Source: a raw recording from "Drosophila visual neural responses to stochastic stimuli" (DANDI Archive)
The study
The authors altered ion channel expression in single neuron types of the fly's motion-detection circuit and asked how the timing of excitatory and inhibitory inputs to the direction-selective T4 and T5 cells relates to their speed tuning.

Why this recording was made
It is one of many recordings of CT1, an inhibitory amacrine cell of the optic lobe, from manipulated and control flies shown visual stimuli. This female carries RNAi against the calcium channel cacophony in CT1. CT1 expresses GCaMP6f (brighter when calcium rises). There is one fluorescence panel, with no labels; which part of CT1 is in view is not stated. The clip lasts about 60 s (195 frames, about 0.31 s apart, each averaging 4 raw frames at a stated 13 Hz, so faster changes are blurred). It is an excerpt from within a longer session (raw frames 2173-2952 of 11577). What was shown on the screen during it is not stored, and the scale is not recorded. Contrast is fixed; there is slight smoothing and 2x enlargement. Stored frames appear already motion-corrected, so black margins and jumps can occur; bleaching is uncorrected. Horizontal stripes or uniform flicker are probably stray stimulus light. The clip was not chosen for its content and may be uneventful.

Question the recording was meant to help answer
How does CT1 calcium behave over time during visual stimulation when cacophony is targeted by RNAi, compared with control flies?

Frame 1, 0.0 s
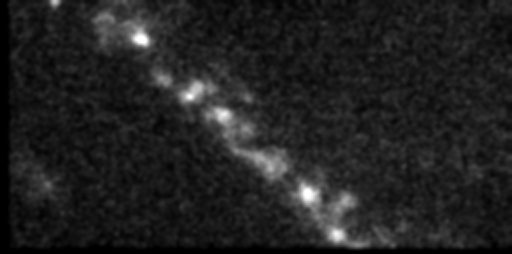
CT1 is a single giant GABAergic amacrine cell in each optic lobe, and the string of varicosities crossing this field is probably one of its terminal layers, either medulla M10 or lobula Lo1. From other work, CT1 places about one terminal in each visual column, and the neurites joining them are so thin that each terminal works nearly as its own electrical compartment. The M10 terminals follow brightening and inhibit T4 dendrites; the Lo1 terminals follow darkening and inhibit T5, helping to set direction selectivity. Here a slender neurite links some of the swellings, fitting that design.

Calcium entering through voltage-gated channels drives GABA release, and cacophony encodes the pore-forming subunit of the fly's Cav2 channel. Its knockdown in CT1 could make terminal calcium smaller, slower or differently timed, though this clip alone, without controls, cannot show which.

At this moment several terminals carry strong GCaMP6f signal, while others and the connecting neurite are dimmer. That unevenness could mean terminals differ in calcium, but terminal volume, indicator amount and focal depth would look the same in one frame. Whether any terminal is responding can be judged only from changes over time.

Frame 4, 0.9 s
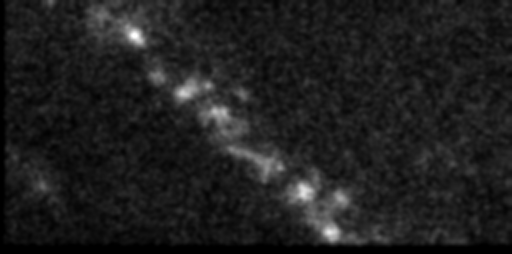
Calcium falls together across CT1's terminals within this first second. They hold their GCaMP6f signal for the first third of a second, then by 0.9 s both mid-chain terminals, the one at the far upper end, the swelling at the end of the neurite and the bright terminal beyond it have each lost roughly 15-25%; the side branch and lowest terminal lose about 12%. The upper-end terminal keeps a bright core, but the signal around it drops as much as in its neighbours. A shared loss of visual drive, closing voltage-gated channels while pumps clear calcium, would produce such a decline, and GCaMP6f is fast enough to follow it.

Faint horizontal banding, probably stray stimulus light, weakens at the same time, so the screen may just have changed. A small focal shift contributes too: the swelling at the end of the neurite changes from a broad body to a thin forked outline as the neurite becomes crisper. Blur alone would spread light around each terminal rather than remove it, but a single fall cannot fully exclude a slip in depth. Nothing here isolates an effect of cacophony knockdown.

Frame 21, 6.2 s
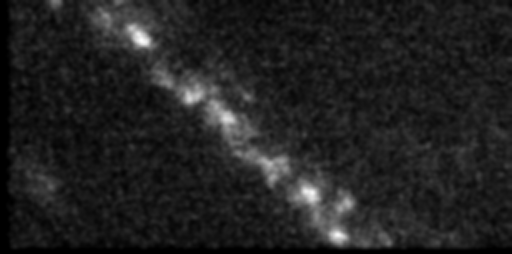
CT1's terminals regain calcium after the first-second fall and then rise together near the end of these five seconds. Their GCaMP6f signal climbs back over about two seconds, levels off until 5.2 s, and steps up a further 5% or so from 5.5 s, peaking near 5.8 s in the mid-chain terminals, the upper-end terminal and the neurite's end swelling. The dimming noted at 0.9 s was therefore not the start of a lasting decline.

Faint horizontal banding strengthens as the final rise begins. If it is stimulus light, visual drive has probably resumed and is opening calcium channels in several columns at once. Smaller frame-to-frame changes are harder to read: the swellings sharpen and blur around 2.8 and 5.2 s, and the neurite's forked end broadens and thins again, so small movements through the focal plane explain much of those.

The same terminals stay brightest throughout, which probably reflects resting calcium, indicator content and terminal volume. One modest rise cannot show whether cacophony knockdown has weakened the response.

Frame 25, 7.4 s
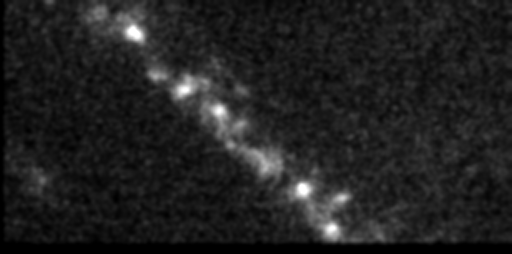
CT1's terminals hold the raised calcium level that began around 5.5 s, and it creeps up slightly over this second. Summed GCaMP6f signal around the chain stays about 5% above its level before the rise, while the faint banding, probably stimulus light, persists. Sustained drive across several columns, with channels staying open against continued pumping, would hold calcium up in this way.

The brighter peaks of the two mid-chain terminals and the one beyond the neurite at 7.4 s are a different matter. Their cores gain signal while the haze around them thins, which fits terminals moving into sharper focus rather than extra calcium filling each swelling. The image also shifts steadily over this second.

The swelling at the end of the neurite stays diffuse but gains total signal, so it appears to share the raised level; the small side branch near the lower terminals changes shape without brightening steadily. Some visual drive evidently still reaches calcium in this knockdown cell, but whether it is smaller than normal remains untested.

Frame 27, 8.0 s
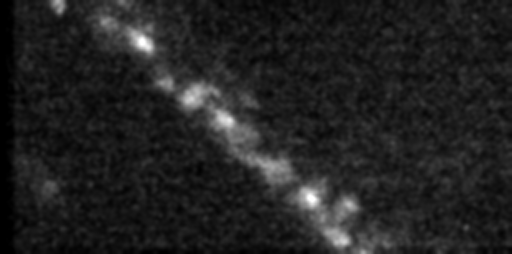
CT1's calcium stays raised through an abrupt displacement of the image. By 8.0 s the whole chain has jumped together, bringing another varicosity into view at its upper end, yet the summed GCaMP6f signal around the terminals is as high as at 7.4 s. The sustained rise therefore survives a change that would be expected to spoil it if it were only a favourable position.

The terminal cores do dim, by about a fifth in the larger mid-chain terminal, but their signal spreads rather than disappears. Several stretch along the direction of the jump, as expected if raw frames in different positions were averaged. Falling calcium would dim a terminal without elongating it. The blank margins move by a similar amount, so the jump is probably mostly a change in alignment correction rather than movement of the fly.

The sharp peaks seen at 7.4 s thus fade with sharpness, which supports the focus explanation for them, while the shared level beneath them persists. The cacophony knockdown's effect on its size remains unresolved.

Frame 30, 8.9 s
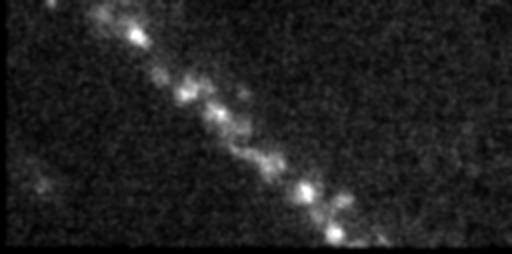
CT1's terminals keep their shared raised calcium as the image settles after the jump, with summed GCaMP6f signal staying about 8-12% above the level before 5.5 s. The mid-chain terminals, the neurite's end swelling and the terminal beyond the neurite all remain high, and the faint stimulus-like banding continues, so common visual drive across columns remains the best explanation.

The lowest full terminal adds a local change on top. Its signal creeps up after 8.0 s and then jumps by almost a fifth in the last step, to 8.9 s. However, it also contracts from a stretched shape to a compact spot near the edge of the imaged area, so recovered focus or better alignment could explain this without more calcium entering.

The smaller mid-chain terminal peaks at 8.6 s and then eases. The nearby side branch fades and partly returns, and the neurite regains its crisp outline. The blank margin shifts back along with the chain. Sustained signal in the lowest terminal, with its shape unchanged, would strengthen the case for a local calcium rise there.

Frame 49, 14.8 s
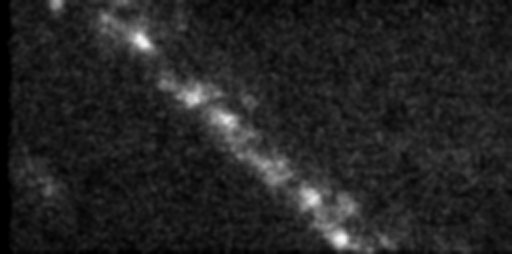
CT1's terminals lose calcium together at 10.8 s, ending a raised period that began around 5.5 s. Summed GCaMP6f signal stays high until 10.5 s, then falls by about 15% within a third of a second in the mid-chain and upper-end terminals, the neurite and its end swelling, and the terminals beyond it; only the side branch does not join at once. The faint banding, probably stimulus light, weakens at the same moment. The end of visual drive would let channels close and pumps clear calcium this quickly across columns.

The fall also lasts. The larger mid-chain terminal loses its compact core only briefly, but total signal stays low for about four seconds, recovering part of the way. That slow partial return suggests calcium first dropped below rest, as rebound or inhibition after a stimulus could cause. Movement does not explain it well, since the terminals sharpen again while still dim. By 14.8 s signal is rising again, although the chain has shifted and the neurite is blurred.

The lowest terminal, my candidate for a local rise, had weakened by 9.8 s, before the shared fall, so that case weakens. Drive can evidently still change calcium in this knockdown cell.

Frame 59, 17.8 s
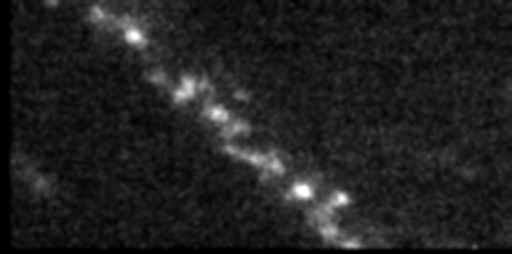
CT1's terminals rise together again and stay raised through these three seconds. The increase under way at 14.8 s brings summed GCaMP6f signal to about 8% above its level over the preceding four seconds, in the upper-end and mid-chain terminals, the neurite and the terminals beyond it. The faint stimulus-like banding returns at about 15.5 s. A second episode of common visual drive explains this better than focus, because the raised level holds while individual terminals sharpen and blur.

On top of it, neighbours at the lower end change in opposite directions. Between 17.2 and 17.8 s the side branch gains about a third and becomes a compact spot, while the lowest full terminal loses more than a third. Local columnar input could separate electrically isolated terminals in this way, but the neurite's end swelling narrows and the chain shifts at the same time, so a tilt or slip of the focal plane is at least as likely.

The terminal beyond the neurite is weakest at 15.4 s and brightens by 17.8 s, partly by becoming more compact. Nothing here separates the effect of cacophony knockdown from normal variation.

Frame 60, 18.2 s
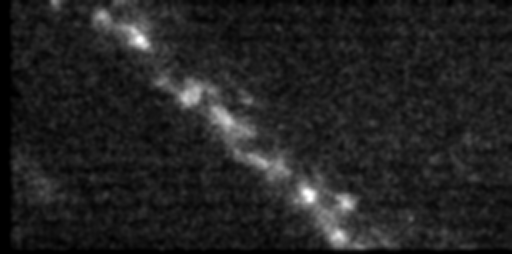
CT1's terminals remain in their raised calcium state while the image moves again. The whole chain shifts along its own axis in a third of a second, and the mid-chain terminals and the upper one stretch in that same direction, so their lower peak GCaMP6f signal is probably spread by motion during averaging; the summed signal of the chain does not fall.

The opposing changes seen at 17.8 s now partly reverse: the side branch loses its bright core, while the lowest full terminal regains one. Local inputs to separate columns could flip like this, but the neurite also softens and its end swelling becomes broad and diffuse again, which favours a focal plane slipping back. The terminal beyond the neurite stays bright but narrows and dims slightly.

Faint horizontal banding is clear in the background and may be stray stimulus light. If the screen is active, the shared raised level is probably the terminals' joint answer to it; whether cacophony knockdown has reduced that answer cannot be told here.

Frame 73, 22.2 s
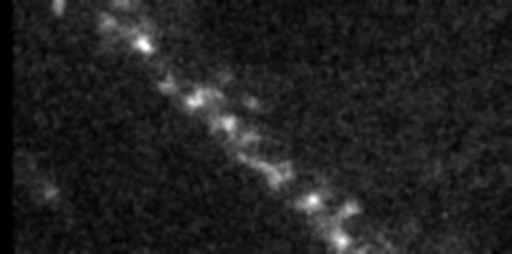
CT1's terminals hold raised calcium until 20.6 s and then lose it together. Summed GCaMP6f signal falls by about 14% within one frame, at 20.9 s, in the upper-end and mid-chain terminals, the neurite and the terminals beyond it, and it stays low to 22.2 s. The faint banding, probably stimulus light, weakens at the same moment. This repeats the falls at 0.6-0.9 and 10.8 s, about ten seconds apart, as a stimulus alternating between roughly five seconds on and five off would produce.

The recurrence strengthens visual drive over chance focal slips, since movement would have to keep the same schedule. It also changes how the local candidate reads: the terminal beyond the neurite is round and brightest at 19.4 s, but its total signal was already raised with the rest of the chain, so mainly its sharpness changed.

The end swelling of the neurite goes from diffuse to broad, then shows a forked outline at 22.2 s as the chain shifts, so the focal plane still wanders. Drive reaches calcium despite cacophony RNAi, through residual Cav2 or other channels, but its normal size is unknown here.

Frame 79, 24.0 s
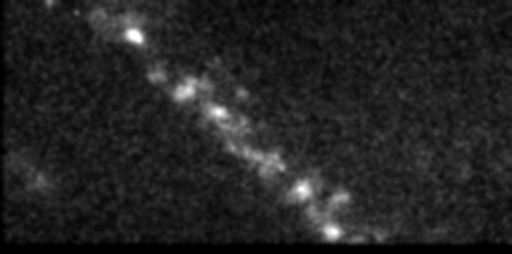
CT1's terminals partly recover calcium over these two seconds without returning to the raised level. Summed GCaMP6f signal climbs by about 8% between 22.2 and 22.8 s and then settles by 24.0 s, while the stimulus-like banding stays weak. The same partial recovery followed the falls at 0.9 and 10.8 s, so calcium probably dips below rest when drive ends and then relaxes, as a rebound in CT1 or its inputs could cause.

The mid-chain terminal nearest the neurite has its strongest core at 23.4 s, spreads at 23.7 s and partly tightens again by 24.0 s. The terminal beyond the neurite looks most compact at 23.1 and 23.7 s and is softer at the end. These fluctuations do not line up across the chain and last only a frame or so, so they are no evidence for separate calcium entry.

The terminal at the upper end finishes with a brighter, rounder core than its neighbours. Local columnar input could do that, but the change appears in a single frame, as the whole chain shifts, so sharper focus is equally likely; it would need to persist through later frames to count as a response.

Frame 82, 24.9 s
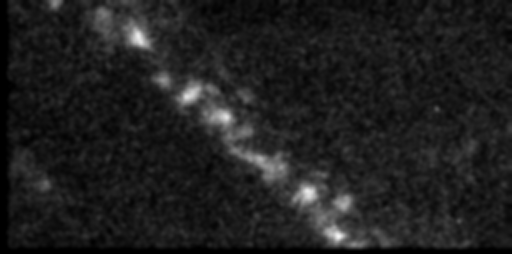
CT1's terminals show no shared calcium response over this second, and the upper-end terminal's brighter core at 24.0 s does not last. Its GCaMP6f signal is already lower at 24.3 s, and by 24.9 s it has stretched along the chain as the tissue shifts. A brief local calcium transient could rise and clear that fast, but the change of shape makes focus or motion at least as likely, so it fails the persistence test set in the last note.

The mid-chain terminal nearest the neurite also loses its sharp peak, while the side branch gathers into a rounder spot. The neurite is continuous at 24.3 s, shortens at 24.6 s as its end swelling turns forked, then reappears. Calcium would not redraw it this way, so the focal plane is probably still wandering.

The terminal beyond the neurite stays bright with only small fluctuations, so resting calcium there seems stable. Whether cacophony knockdown contributes to this quiet remains open.

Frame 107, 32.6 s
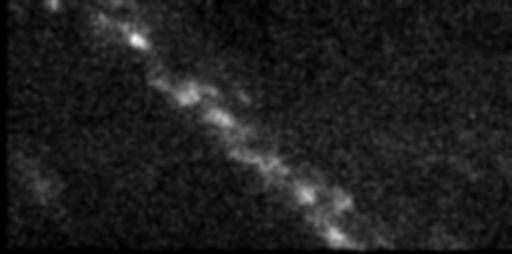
CT1's terminals go through another full episode of raised calcium during these eight seconds. Summed GCaMP6f signal steps up at 26.2 s, stays about 7% above the preceding level until 31.4 s, then falls by about 14% at 31.7 s and remains low to 32.6 s. The stimulus-like banding appears and fades on nearly the same schedule, and the fall comes close to eleven seconds after the one at 20.9 s. Repeated visual drive is therefore much likelier than a slip in depth.

The response is uneven along the chain. The upper-end and mid-chain terminals gain about 10%, while the terminals beyond the neurite gain little, and the nearest of these weakens before the shared fall. Columns may receive different drive, or the lower part of the arbor may be slipping out of the focal plane. The upper-end terminal, bright and compact from 26.2 to 30.2 s, is thus mainly the strongest member of a shared rise rather than a separate local event.

The neurite and side branch soften by 32.6 s, so some blur adds to the final dimming. Knockdown has not abolished stimulus-related calcium, but nothing here shows how much it has reduced it.

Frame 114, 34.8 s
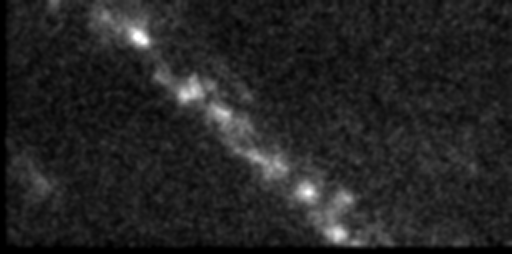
CT1's terminals partly recover calcium after the shared fall at 31.7 s, but not to the level of the last raised period. Summed GCaMP6f signal climbs about 14% by 33.2-33.5 s, slips again around 34 s and is higher at 34.8 s. The stimulus-like banding stays weak, so this resembles the relaxation that followed the falls at 10.8 and 20.9 s rather than a new response. The blurred swellings of 32.6 s also separate into distinct bodies, so regained focus supplies part of the early gain.

The terminals fluctuate separately as they recover. The mid-chain one nearest the neurite has a bright, compact core at 34.5 s but spreads again by 34.8 s, while the larger one beside it dips around 34 s and returns.

The upper-end terminal keeps a compact core in most frames, even as its neighbours soften and recover. That fits a locally higher resting calcium level, but more indicator or a favourable focal position would look the same. It shows no discrete transient, and the effect of cacophony knockdown stays unresolved.

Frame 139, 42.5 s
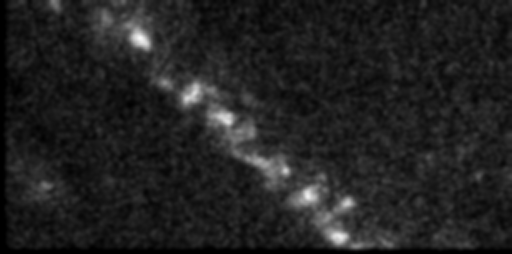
CT1's terminals show another shared but smaller calcium rise, from about 36 to 41 s. Summed GCaMP6f signal is low at 35.7 s, climbs through 36.0-36.6 s, averages about 6% above its previous level and falls again at 41.2-41.5 s, staying low to 42.5 s. The upper-end and mid-chain terminals, the neurite's end swelling and the terminals beyond it all take part. The stimulus-like banding runs over the same five seconds and is strongest at 38.8 s, and the fall again comes about ten seconds after the last, so common visual drive is the likely cause.

The smaller size could mean adaptation, a different stimulus or a slightly less favourable focal plane; low-period signal has changed little, which argues against bleaching as the main reason.

The terminal beyond the neurite has its brightest core at 37.2-38.8 s and weakens by 41.2 s, following the shared rise and fall, though its core also tightens and spreads as the side branch alternates between compact and diffuse. The upper-end terminal softens at 36.0 s and recovers by 37.2 s. How much cacophony knockdown limits these responses remains unresolved.

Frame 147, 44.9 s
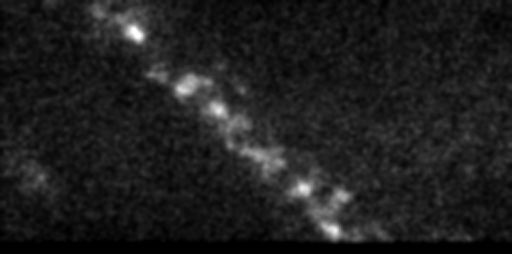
CT1's terminals stay at the low calcium level reached at 41.5 s, without a shared rise, while the stimulus-like banding is weak. Summed GCaMP6f signal changes little apart from a one-frame drop at 44.3 s, strongest in the two mid-chain terminals and the neurite's end swelling, which recovers at once. Unlike the falls that end the raised periods, it does not last, so a momentary slip in depth is more likely than lost drive.

Neighbours also fluctuate out of step. The terminal beyond the neurite regains a compact core by 42.8 s, loses it abruptly at 44.0 s and has partly recovered by 44.9 s. At 44.0 s the mid-chain terminal nearest the neurite does the opposite, reaching its sharpest core and then spreading by 44.6 s. Separate columnar inputs to nearly isolated terminals could do this, but each change lasts only a frame or two and alters the terminal's outline, while the neurite's end swelling shifts between forked and broad, so a tilting focal plane is at least as likely.

The upper-end terminal stays bright, consistent with a stable resting signal. Quiet between stimuli is expected and says nothing about cacophony knockdown.

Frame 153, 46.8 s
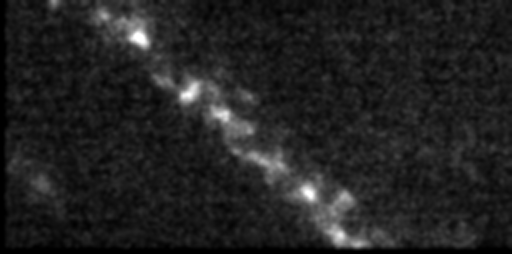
CT1's terminals begin another shared calcium rise at the end of these two seconds. Summed GCaMP6f signal stays low until 46.5 s, then at 46.8 s steps up by about 6%, with the upper-end, larger mid-chain and side-branch terminals and the one beyond the neurite all gaining. The stimulus-like banding returns from 46.2 s, about ten seconds after its previous start at 36 s, so renewed visual drive is the likely cause. A single raised frame cannot show that the rise lasts.

Earlier changes are better explained by focus. The mid-chain terminal nearest the neurite has a compact core at 45.5 and 46.2 s but spreads at 45.8 and 46.5 s. Calcium would have to enter and clear almost every frame to do this, close to the limit of what GCaMP6f could follow. The terminal beyond the neurite likewise blurs at 45.2 s, along with the neurite, and recovers by 45.5 s.

The larger mid-chain terminal tightens into a bright core at 46.8 s, so part of its gain is sharpness, but its neighbours' increase suggests calcium as well. Whether cacophony knockdown blunts this rise remains open.

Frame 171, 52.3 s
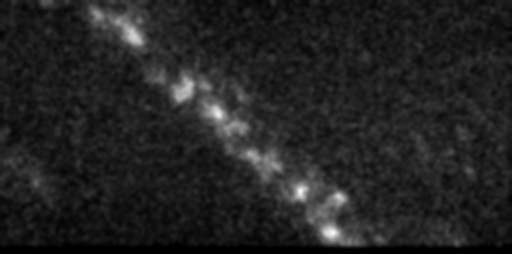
CT1's terminals hold the calcium rise that began at 46.8 s for about four seconds and then lose it together. Summed GCaMP6f signal stays roughly 8% above the preceding low period until 50.8 s, then falls by about a tenth by 51.4 s in all but the side branch, as the stimulus-like banding fades. The fall comes ten seconds after the one at 41.5 s, as expected if repeated visual drive has ended. Signal then rebounds partly by 51.7-52.3 s.

The larger mid-chain terminal's compact core has broadened into two lobes by 47.7 s without losing total signal, so that change is a different slice through the terminal rather than calcium clearing. Its neighbour nearest the neurite keeps a bright core almost throughout, although its total signal dips with the others at 51.4 s.

At the end, neighbours oppose each other: the terminal beyond the neurite is weaker from 51.1 s and smaller at 52.3 s, while the lowest one becomes compact and bright. Separate columnar inputs could do this, but the chain also shifts, and the upper-end terminal stretches and dims, so movement is at least as likely. Cacophony knockdown's contribution remains untestable here.

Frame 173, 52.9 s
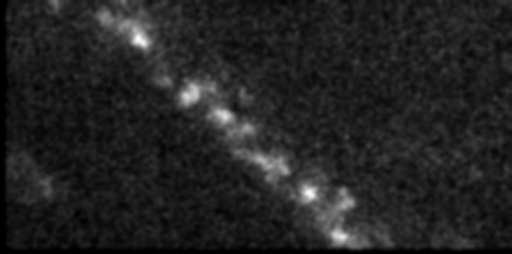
CT1's terminals keep about the same overall calcium level over this half second, and the opposing changes noted at 52.3 s largely reverse. The terminal beyond the neurite, which had shrunk, is broader at 52.6 s and has a bright GCaMP6f core again at 52.9 s. The lowest full terminal loses its strong core at 52.6 s and only partly regains it. Separate columnar inputs could switch this fast, but the side branch also goes from a compact spot to a diffuse one and the chain keeps drifting, so a focal plane moving through the arbor is at least as likely.

The upper-end terminal regains its bright core, so its dimming at 52.3 s was brief and probably due to movement; its resting signal still looks stable. The larger mid-chain terminal stays lobed and its neighbour nearest the neurite merely flattens slightly, giving no sign of shared visual drive. Nothing here tests the cacophony knockdown.

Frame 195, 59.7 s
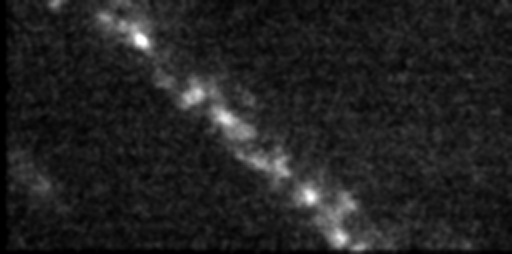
CT1's terminals end the clip with one last shared calcium rise, the weakest of the series. Summed GCaMP6f signal stays low from 52.9 to about 56.6 s, then climbs to average about 5% higher from 57 s to the end, with the upper-end, mid-chain and lower terminals all gaining a little. The stimulus-like banding returns at 56.3 s, ten seconds after its previous start. Visual drive therefore probably still reaches calcium, but less effectively than around 5.5-10.5 s. Since the low-period signal has hardly fallen over the minute, adaptation, a different stimulus or drift out of the best focal plane is likelier than bleaching alone.

At 54.2 s the mid-chain terminals and the one beyond the neurite lose peak signal and recover by 55.1 s. Only the last loses much total signal, and the cores blur as they dim, so this was mainly a slip in depth and not a shared loss of calcium.

The side branch varies between compact and diffuse, ending diffuse at 59.7 s although its total signal is not low. Six raised periods have accompanied banding in this knockdown cell; stimulus records and control flies are needed to judge whether they are smaller or slower than normal.

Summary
CT1 is a giant GABAergic amacrine cell that, from other work, has about one nearly independent terminal per visual column [PMC7069908]. Calcium entry through voltage-gated channels there drives inhibition of T4 or T5. This chain of varicosities and thin neurites is probably M10 or Lo1.

Over the minute, the terminals alternated together between raised and lower calcium about every ten seconds. GCaMP6f signal was raised from roughly 5.5-10.5, 15-20.6, 26-31.4, 36-41, 46.8-51 and 57 s onward, and fell within about half a second at 0.6-0.9, 10.8, 20.9, 31.7, 41.5 and 51.4 s. The chain averaged about 9% brighter when raised, 6-10% in individual terminals. Faint banding, probably stimulus light, strengthened over the same periods. After several falls the signal recovered part of the way over seconds, as if calcium had dipped below rest.

Brief local changes, such as the side branch and lowest terminal swapping brightness at 17.8 s, came with altered outline and fit focal movement at least as well as calcium. The jump at 8.0 s was probably mostly alignment correction.

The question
This movie answers the question in part. In this knockdown cell, calcium rose and fell across all visible terminals in step with the probable stimulus light. The change was confined to CT1: background and the faint patch off the chain did not follow it, and sharpness hardly changed. Focus or leaked light therefore explains it poorly, although a stimulus-locked movement in depth is not excluded. Cacophony RNAi has not abolished visually linked calcium; residual Cav2 or other channels could carry it.

Whether the response is smaller or slower than in controls is not answered. In one control clip, banding with a similar ten-second cycle came with no clear chain-wide change, and other knockdown clips differed in sign, some with strong movement. Stimulus, layer and focus are unknown or unmatched, so these clips cannot be ranked. Averaging to 0.31 s blurs fast responses, and the brightest cores reach the display ceiling. Stimulus timing, traces from raw data and matched controls are needed.

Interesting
First, the raised level shrank from about 12% above the low periods around 5.5-10.5 s to about 5% after 57 s, while the low level stayed nearly flat. Bleaching should lower both, so adaptation, a changing stimulus or drift in depth is likelier. My confidence in the decline is moderate, in its cause low. The full session's traces, aligned to the stimulus record, would test it.

Second, calcium fell quickly when the banding ended, dipped, then partly recovered over two to four seconds at 0.9, 10.8, 20.9 and 31.7 s. Rebound in CT1 or its inputs could do this. Confidence is moderate, since later falls show it less. Repeating one stimulus in knockdown and control flies would show whether Cav2 shapes it.

Third, the upper-end terminal kept a bright core in most frames, and it and the one beyond the neurite showed the largest average response. Drive or resting calcium may differ between columns, but indicator content or focus could explain it. Confidence is low; a calcium-insensitive red marker and a ratio across a z-stack would test it.

